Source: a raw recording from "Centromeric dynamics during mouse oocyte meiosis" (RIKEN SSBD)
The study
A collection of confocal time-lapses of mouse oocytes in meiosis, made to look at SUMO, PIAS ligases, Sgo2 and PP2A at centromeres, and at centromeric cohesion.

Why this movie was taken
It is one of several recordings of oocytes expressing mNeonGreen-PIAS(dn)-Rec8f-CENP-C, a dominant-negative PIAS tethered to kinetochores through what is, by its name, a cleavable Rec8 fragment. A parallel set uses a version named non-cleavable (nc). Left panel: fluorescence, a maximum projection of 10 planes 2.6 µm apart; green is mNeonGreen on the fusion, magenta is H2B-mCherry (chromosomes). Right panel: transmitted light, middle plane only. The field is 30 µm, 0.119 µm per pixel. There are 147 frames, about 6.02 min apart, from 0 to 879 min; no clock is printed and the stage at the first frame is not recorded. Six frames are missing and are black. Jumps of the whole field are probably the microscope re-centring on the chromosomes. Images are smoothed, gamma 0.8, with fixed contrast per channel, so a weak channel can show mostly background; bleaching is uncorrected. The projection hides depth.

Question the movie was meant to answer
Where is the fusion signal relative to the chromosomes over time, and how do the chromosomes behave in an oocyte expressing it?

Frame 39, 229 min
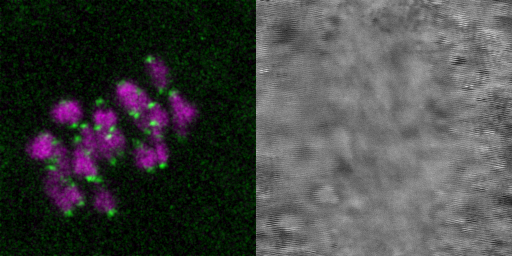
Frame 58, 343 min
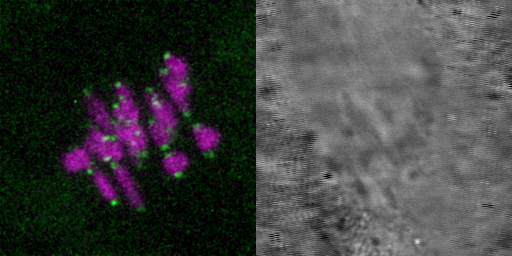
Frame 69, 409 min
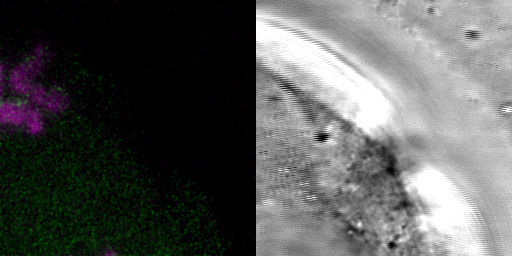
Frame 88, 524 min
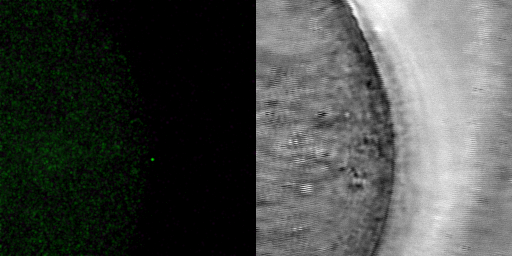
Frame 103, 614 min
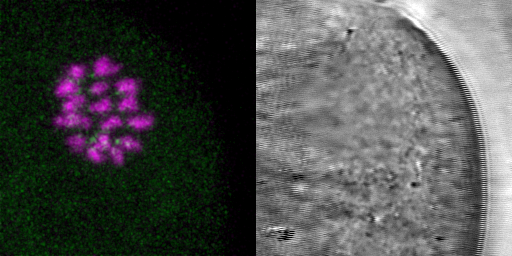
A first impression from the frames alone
Centromeric fusion signal falls through anaphase I, consistent with separase cutting the Rec8 linker. Seen: sharp foci mark bivalent tips up to 397 min. They are 10-20% dimmer as homologs part at 403 min, and only weak signal covers the packed chromatin at 421 min. From the notes' comparison within the dataset: the fusion dims in three other oocytes with this linker, while the non-cleavable version brightens as chromosomes pack. Packing alone should concentrate foci, so the loss points to real release. Inference: centromeric fusion is at least partly open to separase at anaphase I, although Sgo2-PP2A normally protects nearby native Rec8. The Rec8 fragment on CENP-C may lie outside that protection, so the construct could report local separase access. Limits: few frames, cropped chromatin, projection and bleaching.

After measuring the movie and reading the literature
Cuttable kinetochore tag dims around anaphase I
In four of four mouse eggs a glowing tag tied to chromosome attachment sites by a cuttable link was dimmer at the first division than in three of three eggs with an uncuttable link, which fits the link being cut as its name implies, but the cutting enzyme was never blocked and the egg in question shows only a small early drop.

The tests that would settle the cause are missing: no oocyte had separase, Sgo2 or PP2A perturbed, and only projections are available.

Kinetochores on mouse bivalents carry sharp green foci through metaphase I. When homologs part at frame 68 (403 min), the brightest foci are 15% dimmer than one frame earlier and 28% below baseline. The reader saw that correctly. But summed focal signal relative to H2B is the same at frame 68 as at frames 66 and 67, so this oocyte does not show a release tied to separation. At 421 min only a corner of chromatin is in view, and equal crops of earlier frames are as dim about one time in ten. The main movie alone does not establish the claim.

The dataset gives better support. At separation, the brightest foci are at 0.70-0.76 of metaphase in four of four cleavable oocytes and 0.81-1.00 in three of three non-cleavable ones. In telophase they are 0.52-0.62 in three of three, versus 1.18-1.57 in three of three. The clearest cases are L52 and L42, where focal signal falls to 0.58 of metaphase relative to H2B with nearly all chromatin in view.

The contrary measurements limit this. Groups overlap one frame after separation and in late metaphase II; one non-cleavable oocyte ends at 0.50. In L33, integrated green keeps pace with H2B through early anaphase. Cleavable oocytes also rebound briefly in telophase. The separation has a chance of 1/35, but 1/12 when stratified by day. Projection and cropping could have produced the main movie's late drop; they are unlikely to produce the L52 loss.

Separase cutting the Rec8 linker remains the best explanation, at about 80%. What is seen is linker-associated dimming in seven oocytes; cutting, and separase as its agent, are inferred. The further claim, that the fragment escapes Sgo2-PP2A protection, is untested.

It would also be unsurprising. A chromatin-anchored Rec8 fragment is already used as a separase sensor in mouse oocytes (PMC12017502), and centromeric Rec8 itself is cut in meiosis I although SGOL2 is plentiful there (PMC8629431). What remains is the CENP-C anchor and PIAS cargo. The constructs are named for this outcome. Their likely source, Ding et al. 2018, was found only as a citation and not read. This looks like a working design control with little new biology.

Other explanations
1. Bleaching (under 3%). Pre-anaphase decay is 0.1-1.7% per frame in cleavable and 1.4-2.5% in non-cleavable oocytes; it cannot give a halving in one frame.

2. Depth, cropping, projection or chromosome geometry (about 10% as the full cause across oocytes; enough to explain the main movie's frames 69-71). For: edge crops overlap frame 71; two of three non-cleavable oocytes dip to 0.81-0.82 at separation; non-cleavable 160628 L16 has focal/H2B of 0.76-0.80 before anaphase; planes are 2.6 µm apart and the maximum projection is non-linear. Against: L52 and L42 fall to 0.58 with H2B at 0.91-0.92, versus 0.88-1.09 in non-cleavable oocytes.

3. Splitting of sister or homolog foci without release (about 3%). Summed focal signal, not only peak height, falls in L52 and L42; for main and L33 this rival is not excluded.

4. CENP-C leaving kinetochores (about 2%). The non-cleavable fusion, on the same named anchor, rises.

5. Linker-specific degradation, expression or day difference rather than separase (about 5%). Not excluded; only one non-cleavable oocyte shares the day of three cleavable ones.

Side point: in cleavable oocytes green/H2B rebounds to 0.90-1.34 at +5 to +10 (up to 1.76 in one L33 frame). In non-cleavable 160701 L16 H2B stays at 0.73-0.85 of metaphase, so both chromosome sets may be in view, inflating its rise. 'Packing alone should concentrate foci' is not established.

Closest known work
Nearest opened: PMC12017502 (passages). H2B-mScarlet-hRec8(297-506)-mNeonGreen in live mouse oocytes, cut with the same timing as the Scc1 sensor. Same: Rec8-fragment linker, fluorophore lost from chromosomes. Differs: nucleosome anchor, no PIAS cargo. Left as new: only the CENP-C anchor and PIAS cargo, probably already in the unread source paper.

PMC8629431 Ogushi 2021 (opened): centromeric Rec8, distinct from pericentromeric Rec8, is cut in meiosis I although SGOL2 is abundant near centromeres. Differs: native Rec8, no tethered reporter.

PMC9656630 review (passages): separase-dependent kinetochore individualization; Rec8 phosphomutant sensors; lists Meikin, a CENP-C interactor, as a candidate substrate and cites Maier 2021, which was not opened.

PMC12436617 (passages): Scc1 sensor in separase knock-out and wild-type oocytes; cites Ding 2018.

PMC8013787 (passages): no such sensor passage found.

PMC4412405 (abstract only): C. elegans CPAR-1 tag lost from chromosomes at anaphase I, separase-dependent; other organism and substrate.

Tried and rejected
- Main-movie frames 69-71 as proof: cropped; edge-crop control overlaps.
- Main-movie frame 68 as an anaphase-specific loss: summed focal/H2B is unchanged from frames 66-67.
- Frame 68-type step alone: two of three non-cleavable oocytes also dip by about 18%.
- +1 frame alone and late metaphase II as linker readouts: top-20 groups overlap.
- Frame before separation as evidence of early cutting: groups overlap, 0.82-0.96 versus 0.84-1.02.
- Green/red alone at telophase: rebounds in cleavable oocytes and H2B changes with overlap.
- Cytoplasmic green as a sign of released fusion: no consistent rise; confounded by field and cell edge.
- other2 could not be shown with view_frames; it was viewed by script.

